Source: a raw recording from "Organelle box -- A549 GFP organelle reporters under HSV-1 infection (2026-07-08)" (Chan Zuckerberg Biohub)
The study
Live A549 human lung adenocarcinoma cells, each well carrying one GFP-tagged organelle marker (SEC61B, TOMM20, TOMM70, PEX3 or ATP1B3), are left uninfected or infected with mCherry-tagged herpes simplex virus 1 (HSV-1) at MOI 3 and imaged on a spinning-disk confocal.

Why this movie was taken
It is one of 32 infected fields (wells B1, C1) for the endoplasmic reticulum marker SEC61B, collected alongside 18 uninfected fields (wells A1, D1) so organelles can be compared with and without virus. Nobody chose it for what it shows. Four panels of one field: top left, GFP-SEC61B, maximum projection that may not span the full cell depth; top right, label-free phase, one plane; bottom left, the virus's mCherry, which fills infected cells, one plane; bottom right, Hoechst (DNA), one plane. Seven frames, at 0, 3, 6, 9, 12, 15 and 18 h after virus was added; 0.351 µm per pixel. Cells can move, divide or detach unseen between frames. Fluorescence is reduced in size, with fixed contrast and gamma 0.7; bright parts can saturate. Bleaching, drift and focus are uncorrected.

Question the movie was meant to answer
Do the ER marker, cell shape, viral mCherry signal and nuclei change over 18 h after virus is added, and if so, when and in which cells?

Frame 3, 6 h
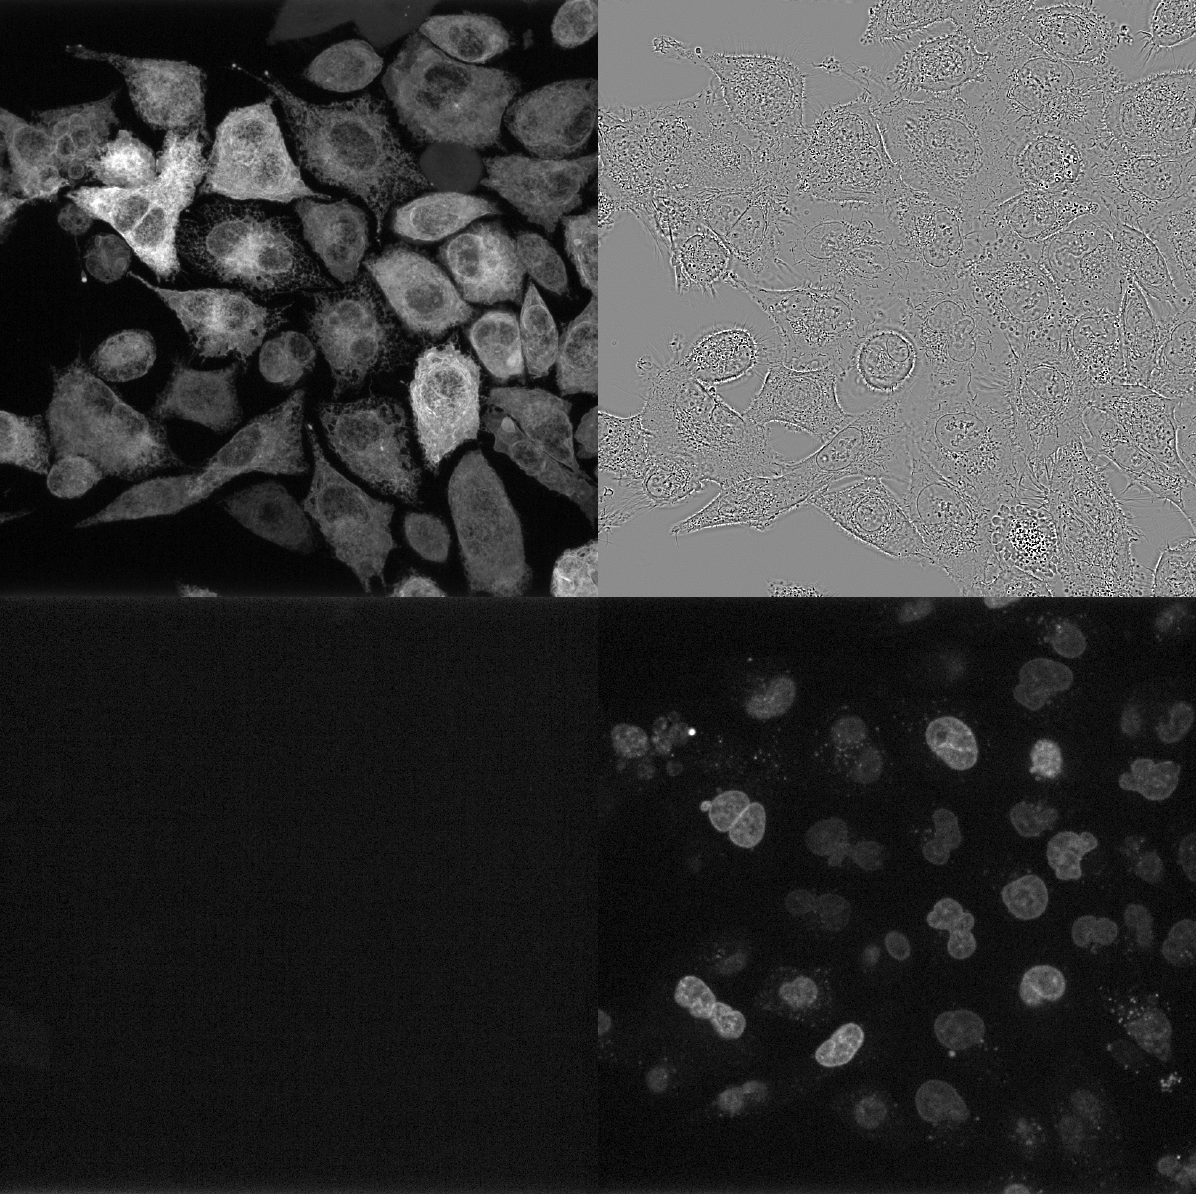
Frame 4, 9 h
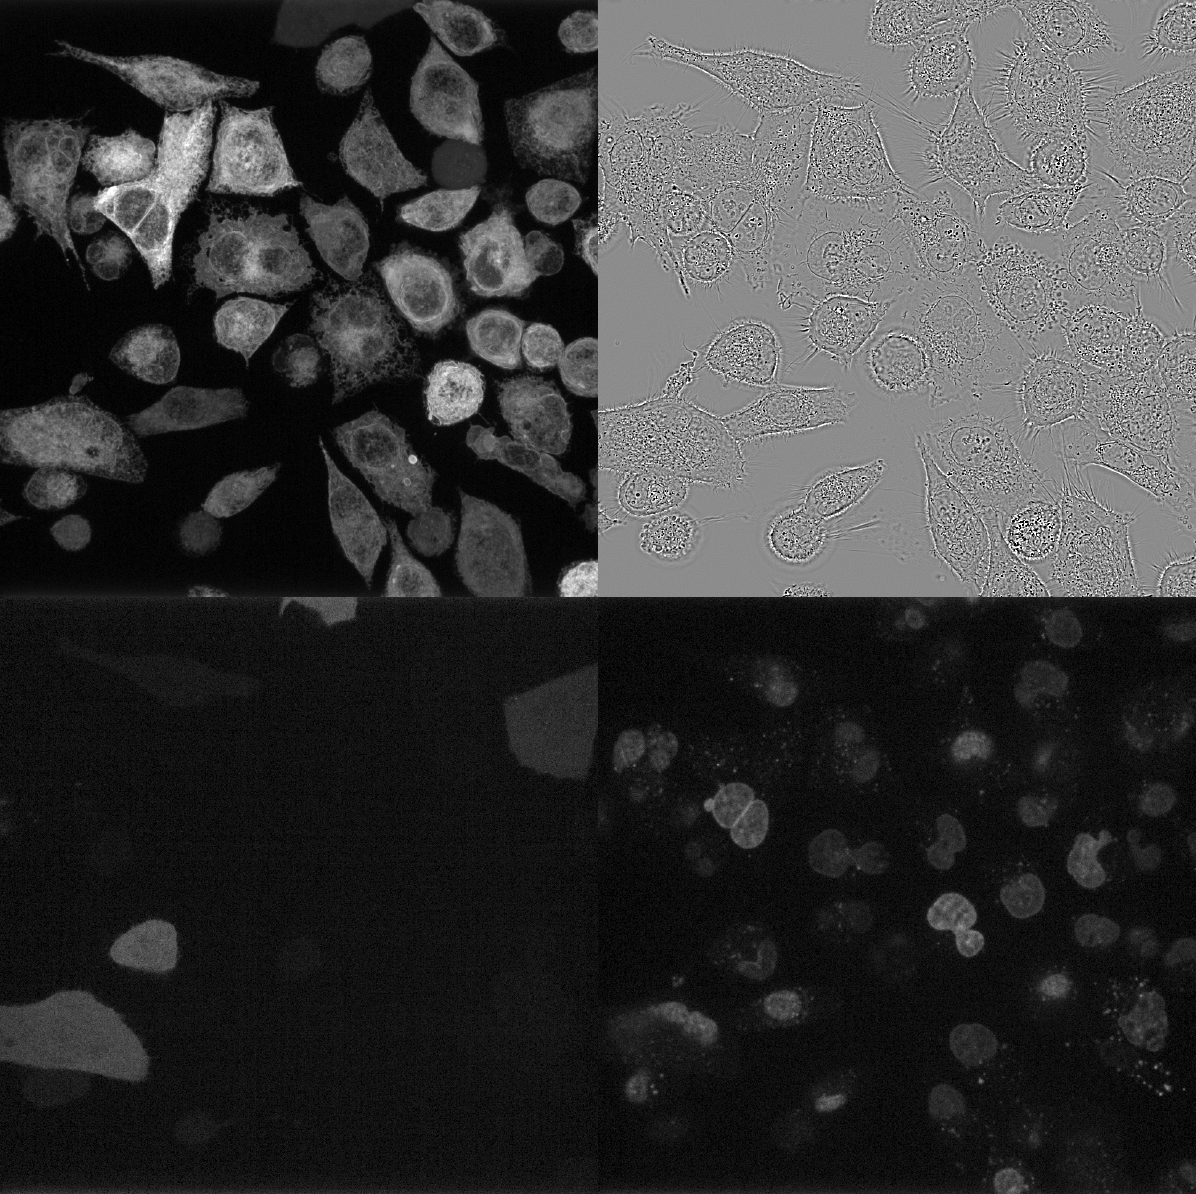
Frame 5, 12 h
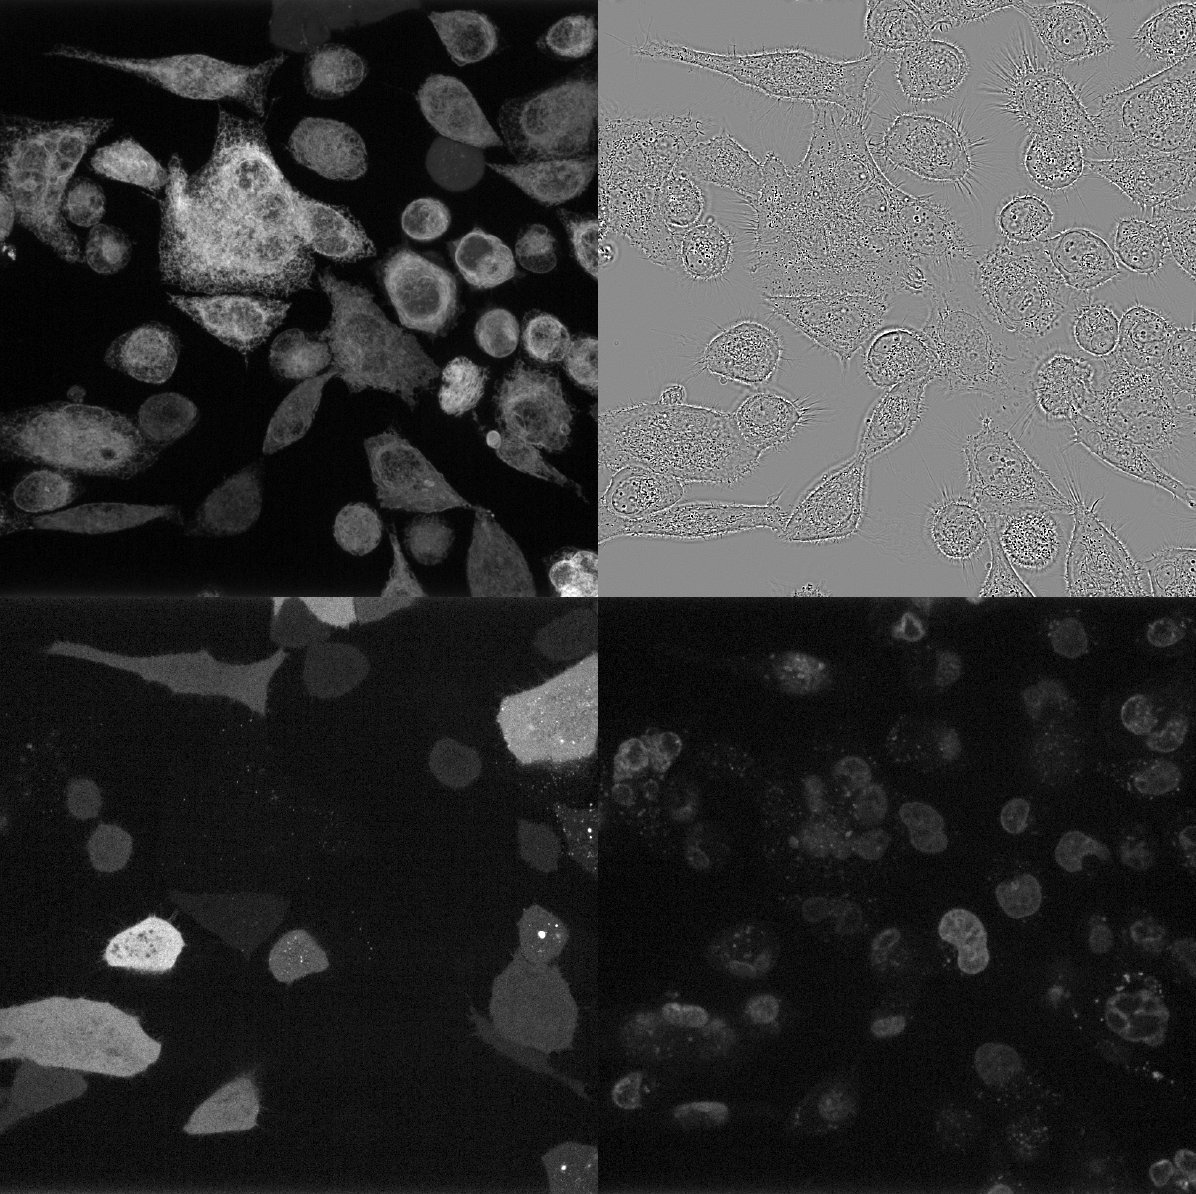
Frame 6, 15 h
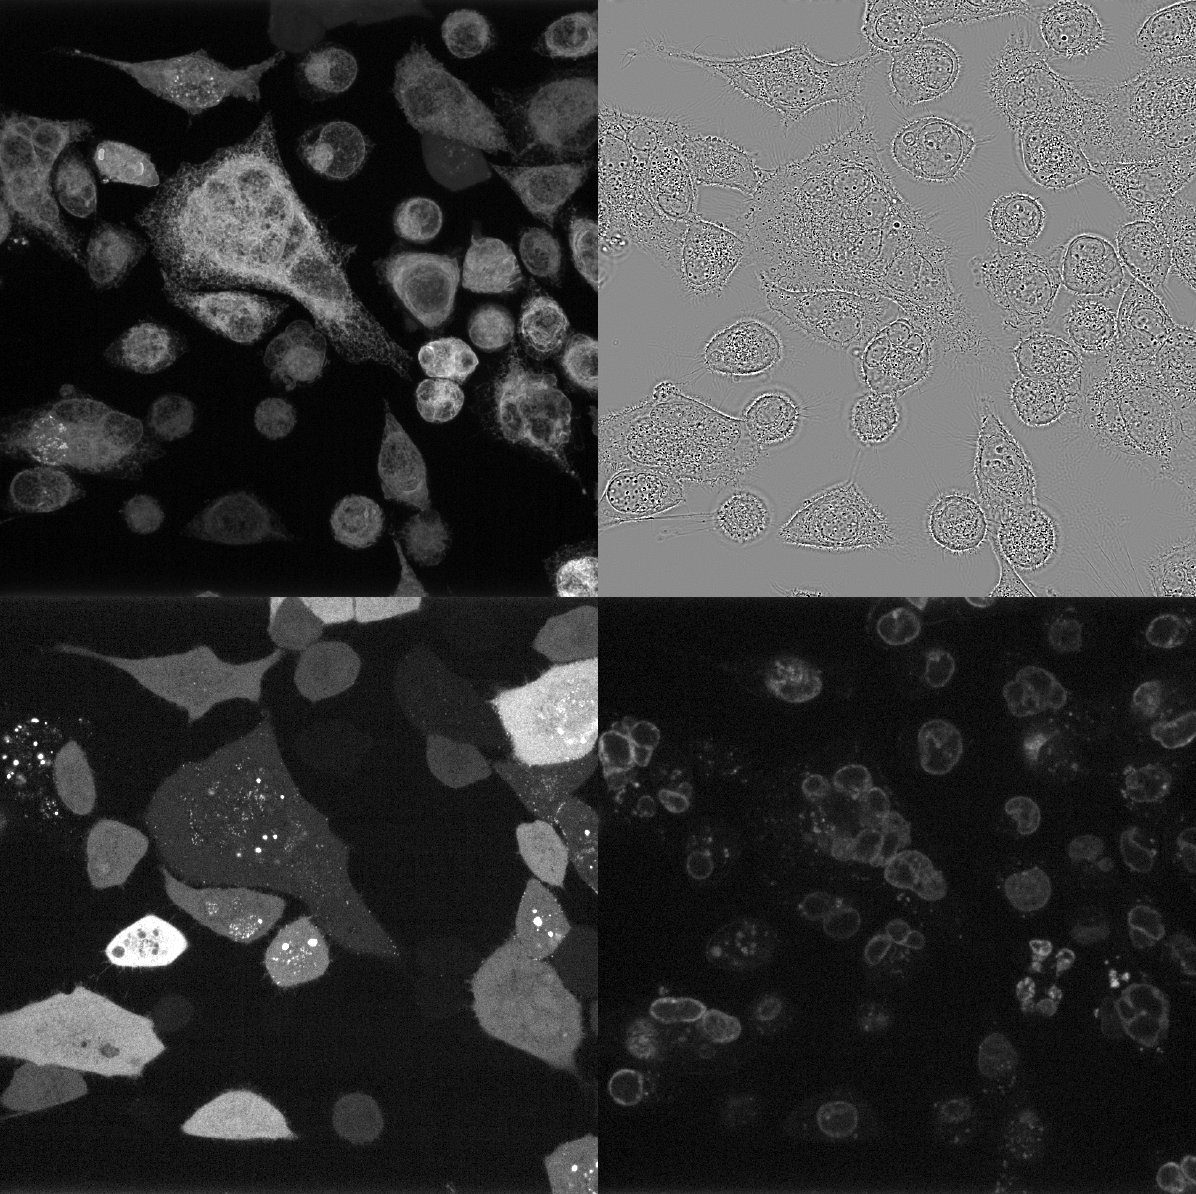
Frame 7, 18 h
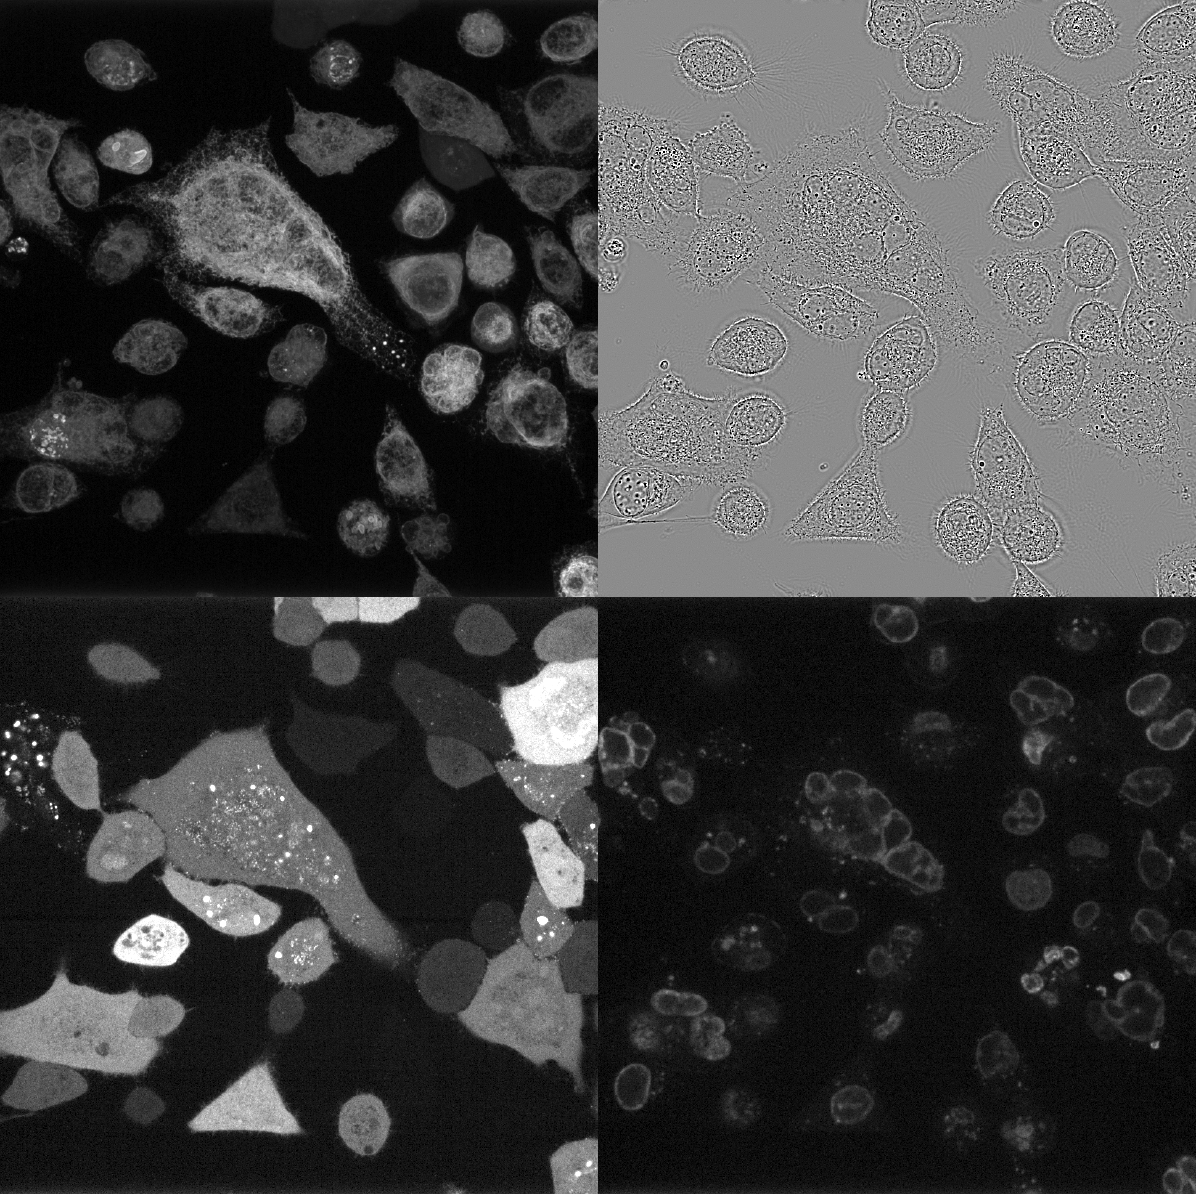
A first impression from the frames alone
Cells fuse into a syncytium before their cytoplasm shows diffuse viral mCherry, while brighter-mCherry neighbours stay separate. By 12 h the interior cells appear as one expanse with fairly even SEC61B and many nuclei, yet diffuse mCherry is at background. By 15 h mCherry fills one outline evenly. The brighter-mCherry cell just below, and the compact brightest cell, keep their own borders through 18 h. HSV-1 glycoproteins are known to drive fusion, so the most reporter-rich cells might be expected to fuse most. Inference: fusion may be limited by receptor, contact or incoming virions, bright cells may resist fusion (superinfection-type or receptor loss), or mCherry may be late or diluted in the merged cytoplasm.

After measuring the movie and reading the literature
Infected lung cells fuse before red reporter builds
In one group of herpes-infected lung cells (one clear case in four infected fields examined), touching cells merged into a giant cell while the virus's red reporter was only just detectable in them, whereas a redder cell pressed against the giant cell kept its own border.

What could not be tested comes first. There is no membrane dye, no glycoprotein or receptor stain, no frames between 9 and 12 h, and no contact-matched tally across the 32 fields. The cause of fusion, the exact order of fusion and reporter onset, and any rule about bright cells are therefore untested.

What is seen: between 9 and 12 h touching A549 cells become one large cell. At 9 h dark gaps separate them and their SEC61B levels differ about threefold. At 12 h the gaps inside the mass are gone, the ER signal is fairly even apart from a dimmer right neighbour, total SEC61B is roughly what the separate cells held, and many nuclei lie in one sheet. The maximum projection could hide overlap, but single-plane phase and mCherry also show one cell by 15 h.

The first reader put mCherry at background at 12 h. That needs correcting. No member was detectable at 9 h, but at 12 h the outline carries a faint signal, about 13 units above local background (control discs SD 1.6, maximum 5.7), below 1% of the brightest cell per pixel. The 'neighbour later absorbed' already shared it; a second cell probably joined by 15 h.

Do brighter cells stay separate? The cell just below does, with a lasting gap, and a touching positive pair at lower left keeps unequal levels (by eye). But the brightest cell touches nothing, an mCherry-negative neighbour also failed to fuse, and in C_1_1 a weakly positive cell fused with a negative one. Low density misleads too: by 18 h the merged cell's integrated mCherry is about three times that of the brightest, partly saturated cell.

The strict observation is 1 of 3 mergers and 0 of 3 other infected movies. Two of those show mergers, one only probable, of cells weak or negative at 9 h, but they are strongly red in the first merged frame. Two uninfected fields show neither sheets nor red signal.

The simplest account is known HSV-1 glycoprotein-driven fusion among spread, touching, early-stage cells, with a reporter detected late and later diluted. The nearest paper opened, PMC5962101, reports that rounding cells can no longer fuse, that infected cells lose nectin-1 and that a syncytial gB mutant prefers uninfected neighbours, though untreated wild-type fused little. PMC5671993 shows reporter onset varying by over 3 h. What remains new is one live example, too little to establish a fusion window.

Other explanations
1. Overlap or close packing, not fusion: about 7%. Against: gaps vanish, SEC61B evens out, mCherry is even, nuclei cluster. For: no membrane label; SEC61B is a maximum projection; a SEC61B step to the right neighbour remains at 12 h (1270 against 744).

2. Active resistance of reporter-bright cells (receptor loss or superinfection-type exclusion) as the main cause of sparing: about 14%. For: the lower cell borders the mass for 6 h and stays separate; a positive touching pair at lower left stays unequal. Against: a reporter-negative neighbour also failed to fuse; in C_1_1 a weakly positive cell did fuse with a negative one.

3. Fusion by incoming virions: about 4%. Against: cells are still separate at 9 h, and such fusion would be expected in the first few hours (established knowledge).

4. Dilution of mCherry from one positive partner as the sole cause: about 5%. Against: no member was above background at 9 h, and integrated mCherry at 12 h is about 5% of one bright cell. Dilution matters later: at 18 h the merged cell holds 19.8e6 against 6.55e6 for the brightest, partly saturated, cell.

5. Syncytial variants in the virus stock: not testable here; compatible with the leading explanation.

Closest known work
PMC5962101 (opened, passages): nearest. HSV-1 syncytia in Vero cells with salubrinal or gB-syn; nectin-1 downregulated in infected cells; gB-syn prefers uninfected neighbours and fuses more at lower MOI; cells rounding from CPE could no longer fuse. Same: fusion depends on infection stage and neighbour state. Differs: population assays, other cells, no live single-cell ordering against a reporter; untreated wild-type fused little. Left as new: one live A549 example of fusion complete at about 1% reporter level.
PMC5671993 (opened, passages): CMV-driven mCherry-NLS HSV-1, MOI 5, Vero; reporter onset varies by more than 3 h. Same: asynchronous mCherry. Differs: no fusion; earlier onset (mostly 100-300 min).
PMC4810564 (opened, passages): alphaherpesvirus superinfection exclusion by 2 h, gD-independent; about virion entry, not cell fusion.
PMC10675736 (opened, passages): strain-dependent HSV-1 syncytia, fixed Vero at 24 h.
PMC10950026 (not opened, abstract): gD downregulates nectin1.
PMC12499918 (not opened, abstract): evolution of syncytial HSV-1.

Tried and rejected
GFP bleed-through: rejected, GFP-bright cells at 9 h are not positive. Halo from the bright lower neighbour: rejected, the faint signal follows the merged outline and reads 9.5 at its far top. Drift: at most 4.3 px. Noise: null SD 1.57, maximum 5.7. Projection: SEC61B is a maximum projection and could hide an overlap, but phase and mCherry are single planes and also show one continuous cell at 15 h; at 12 h the faint mCherry follows the same outline. 3 h sampling could hide the true order of fusion and reporter onset. Automatic 12 h mask failed; a hand-drawn polygon was used. Left multinucleate cell (diffuse -1, 10, 67, 176 at 9-18 h): several nuclei already at 6 h, merging not seen, so not counted. B_1_0 as fusion: rejected, levels stay unequal. Extra check for bright-cell fusion: the mCherry panels were plotted for the whole field, not the crop, so they were read by eye only; no merger of two mCherry-bright cells was identified. A full contact-matched tally was not done.

